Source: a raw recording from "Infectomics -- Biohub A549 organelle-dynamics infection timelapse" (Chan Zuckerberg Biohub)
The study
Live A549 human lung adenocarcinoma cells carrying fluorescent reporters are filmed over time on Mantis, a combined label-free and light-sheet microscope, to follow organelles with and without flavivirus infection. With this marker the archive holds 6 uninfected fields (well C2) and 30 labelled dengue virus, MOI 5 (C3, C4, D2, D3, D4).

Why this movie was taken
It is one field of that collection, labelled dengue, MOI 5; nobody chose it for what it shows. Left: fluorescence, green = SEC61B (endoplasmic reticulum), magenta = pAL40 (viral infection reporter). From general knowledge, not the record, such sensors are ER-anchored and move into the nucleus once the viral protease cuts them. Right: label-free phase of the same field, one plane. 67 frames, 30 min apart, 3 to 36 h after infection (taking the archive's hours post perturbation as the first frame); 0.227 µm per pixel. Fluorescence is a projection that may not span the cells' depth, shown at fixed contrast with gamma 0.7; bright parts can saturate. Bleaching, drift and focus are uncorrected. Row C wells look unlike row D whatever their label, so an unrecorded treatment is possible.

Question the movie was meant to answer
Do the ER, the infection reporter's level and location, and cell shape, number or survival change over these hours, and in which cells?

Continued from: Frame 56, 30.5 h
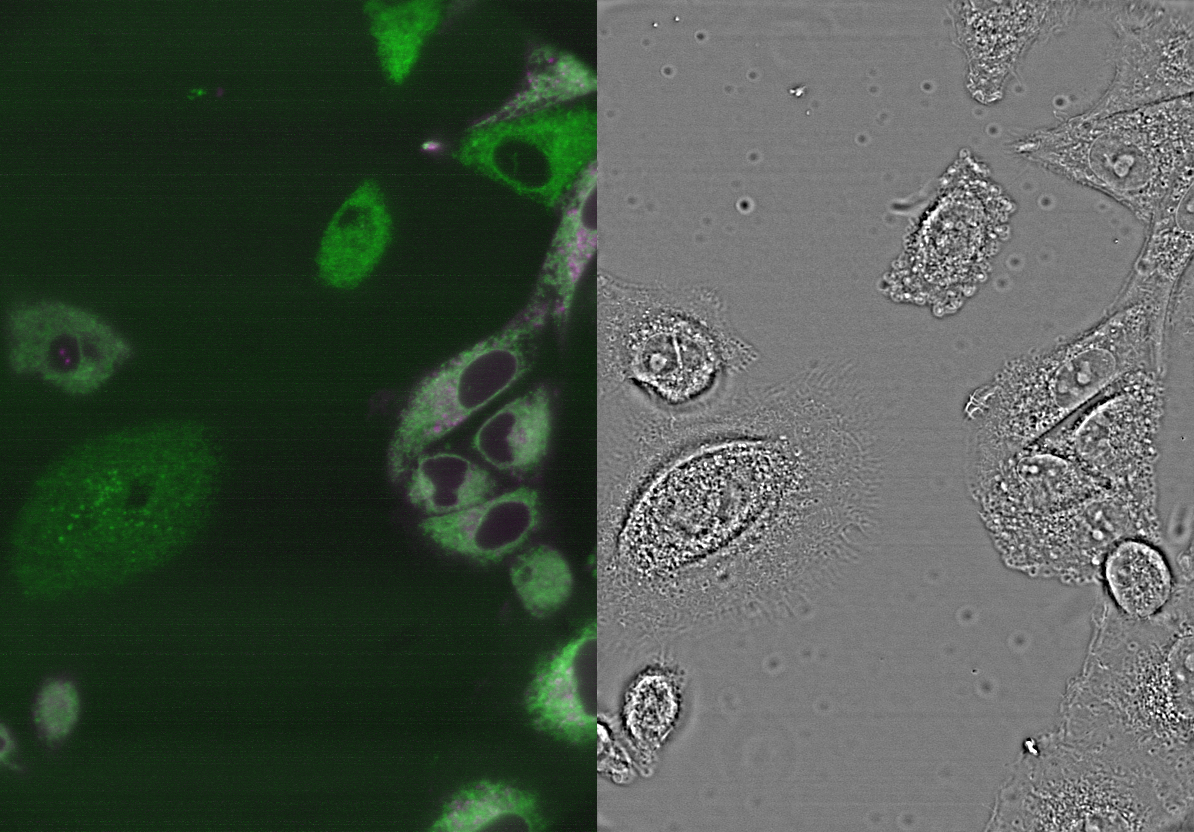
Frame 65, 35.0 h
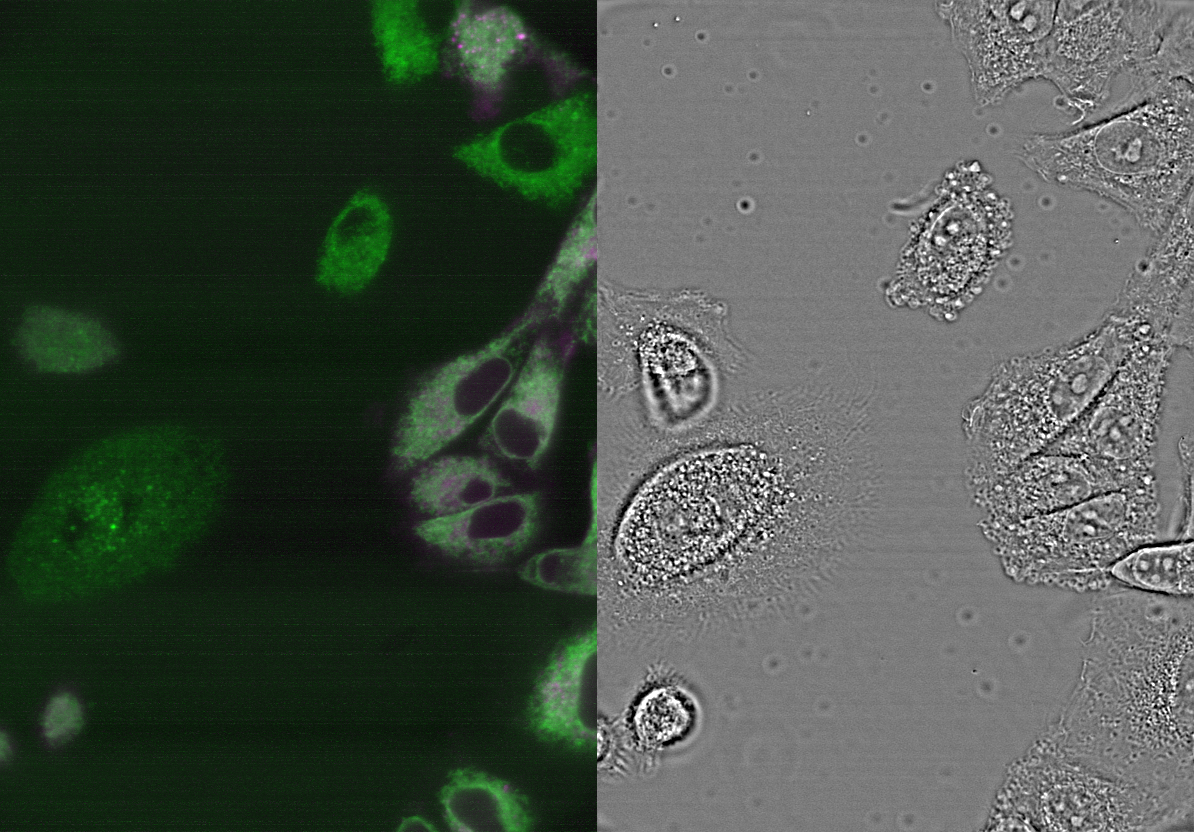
The delayed product of the lowest group cell's division completes spreading. It stays spherical through 32.0 h, sends out a pointed arm at 33.0 h and is spindle-shaped by 33.5 h. A SEC61B-lined nucleus emerges by 34.0 h and remains dark in pAL40, so this was slow re-adhesion, not death, before it crawls toward the field edge. The middle cell's daughters differ: one nucleus rounds out, while the other stays lobed and is temporarily covered by ER.

At the lower field edge another pAL40-positive cell probably divides: it rounds at 34.0 h, at 34.5 h blebs with ER around a narrow slit where a nuclear void had been, and by 35.0 h has a new oval, SEC61B-lined nucleus that stays dark in pAL40; any sister is out of view.

The vacuolated cell contracts and thickens beside a smooth protrusion lacking SEC61B and pAL40, perhaps a large bleb; ER hides its nucleus from 33.0 h, and its pAL40 foci fade by 34.5 h. The compact lower-edge body tightens further; nearly 20 h without respreading suggests arrest or death, with no known cause.

The blebbing SEC61B-bright daughter survives with its nucleus intact. SEC61B clusters brighten near the large binucleate cell's nuclei, perhaps ER aggregation, without pAL40. Resolved nuclei still give no evidence of cleavage, which does not exclude infection.

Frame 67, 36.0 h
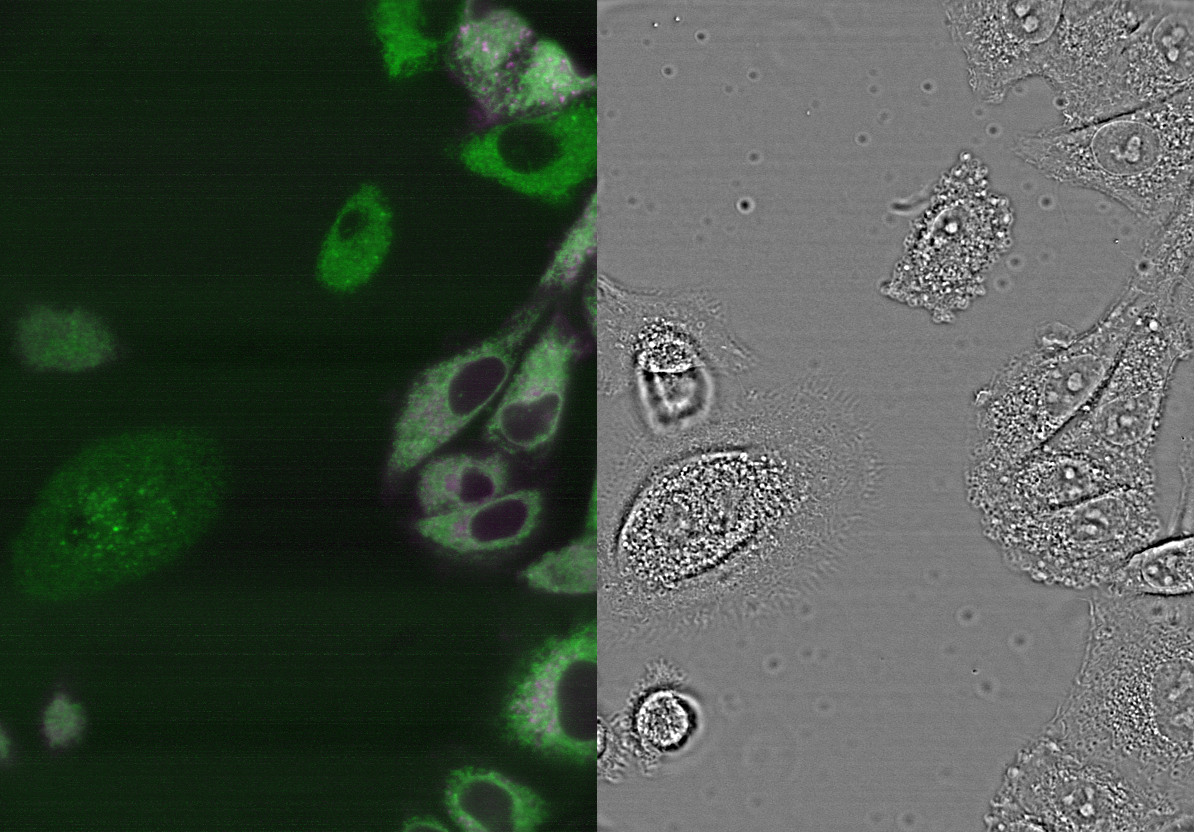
By the end of the movie, these cells are still crawling and reshaping their nuclei, with no clear sign that viral protease has released the sensor. At the top, a pAL40-positive cell moves in from outside the field. SEC61B-rich cytoplasm appears by 35.5 h where mostly pAL40-bearing, SEC61B-poor cytoplasm lay at 35.0 h, and by 36.0 h the cell abuts another pAL40-positive cell there, again consistent with ER following an advancing edge.

In the tight group, one nucleus deepens its notch at 35.5 h, where the densest ER and pAL40 lie against it, and then partly rounds, while the smaller lobed nucleus also fills out. Crowded perinuclear organelles probably press on the envelope. ER briefly hides the nucleus of the blebbing daughter and covers that of the spindle-shaped division product, though phase still shows both, favouring height or focus.

The contracted vacuolated cell and lower-edge sphere do not recover. Resolved nuclei hold about half or less of the pAL40 signal of the surrounding cytoplasm, no more than at the start. By 36 h this argues against strong protease activity in the sensor-bearing cells, since translocation of a comparable sensor began about 8 h after infection (PMC9640912); cells without pAL40 cannot report.

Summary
The A549 cells keep crawling, remodelling contacts and dividing through 36 h. pAL40-bearing ruffles advance first and SEC61B-marked ER follows, while retraction packs the ER and respreading opens it again (5 to 6 h). Contacts break and re-form, and a tight group that first looks like one multinucleate cell separates at 9 to 10 h.

Mitosis reorganises the ER reversibly. The SEC61B-bright cell rounds at 13 h and is two daughters by 13.5 h; a pAL40-positive cell divides at 19.5 to 20 h, and two group neighbours at 27.5 to 29.5 h. Cells cut by the field edge probably divide at 12.5, 15.5, 16 and 34.5 h. ER surrounds an irregular centre, then SEC61B-lined envelopes return, often lobed. One daughter stays spherical until 32 h before respreading.

Other cells decline or change. The visible product of the 15.5 h lower-edge division never respreads, the smaller binucleate, vacuolated cell contracts after 33 h, and one SEC61B-bright daughter blebs but survives. The large binucleate cell gains SEC61B clusters and a dense granular centre. Both markers fade, most steeply before 13 h, as they do in another row C dengue well, so bleaching probably contributes.

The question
The movie answers this partly. ER distribution, cell shape and cell number clearly change, chiefly with motility and division (6, 10, 13.5, 20 and 29.5 h). Most followed cells survive, but the lower-edge and vacuolated cells look unhealthy at 36 h. Lasting ER clustering appears mainly in the large binucleate cell (21.5 and 36 h), whose faint early pAL40 falls to background by 17.5 h.

No clearly resolved nucleus accumulates pAL40; the brighter nucleus of the smaller binucleate cell at 3 h matches its partner by 3.5 h, and focal signals from 23.5 to 33 h never fill a nucleus. Across detected nuclei, the median nuclear-to-perinuclear pAL40 ratio stays at 0.4 to 0.6, as in row C dengue well C4. In dengue well D4 the same ratio rises from 0.6 to about 1.5 by 15 h and 4 by 24 h, so the sensor can report within this time. The sensor-bearing cells here therefore show no detectable protease activity. Whether infection failed, was blocked by an unrecorded row C treatment or stayed below detection is unknown, and cells without pAL40 cannot report. No change can be assigned to dengue without viral staining and matched, well-populated controls.

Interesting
1. Multilobed nuclei become fewer and larger in the tight group between 10 and 21.5 h. Lobes may expand and merge after an unseen aberrant mitosis, resembling the lobed young nuclei seen later. Confidence is moderate for the change and low for fusion, since overlap could hide lobes. Three-dimensional imaging of H2B and lamin from mitosis onward would test this.

2. The large binucleate cell concentrates granules around its nuclei and forms SEC61B clusters by 36 h. This could be ER aggregation, ER-phagy or stress in an ageing polyploid cell; infection remains possible. Confidence is high for the clusters and low for the cause. Dengue NS3 or dsRNA staining, LAMP1 and ER-phagy markers, and correlative electron microscopy would separate these.

3. pAL40 enters ruffles before SEC61B, suggesting a soluble or plasma-membrane pool that could set the baseline nuclear signal. Confidence is moderate, because thin ER may be undetected. Membrane markers, fractionation, FRAP and an uncleavable sensor, in infected and uninfected cells, would test it.

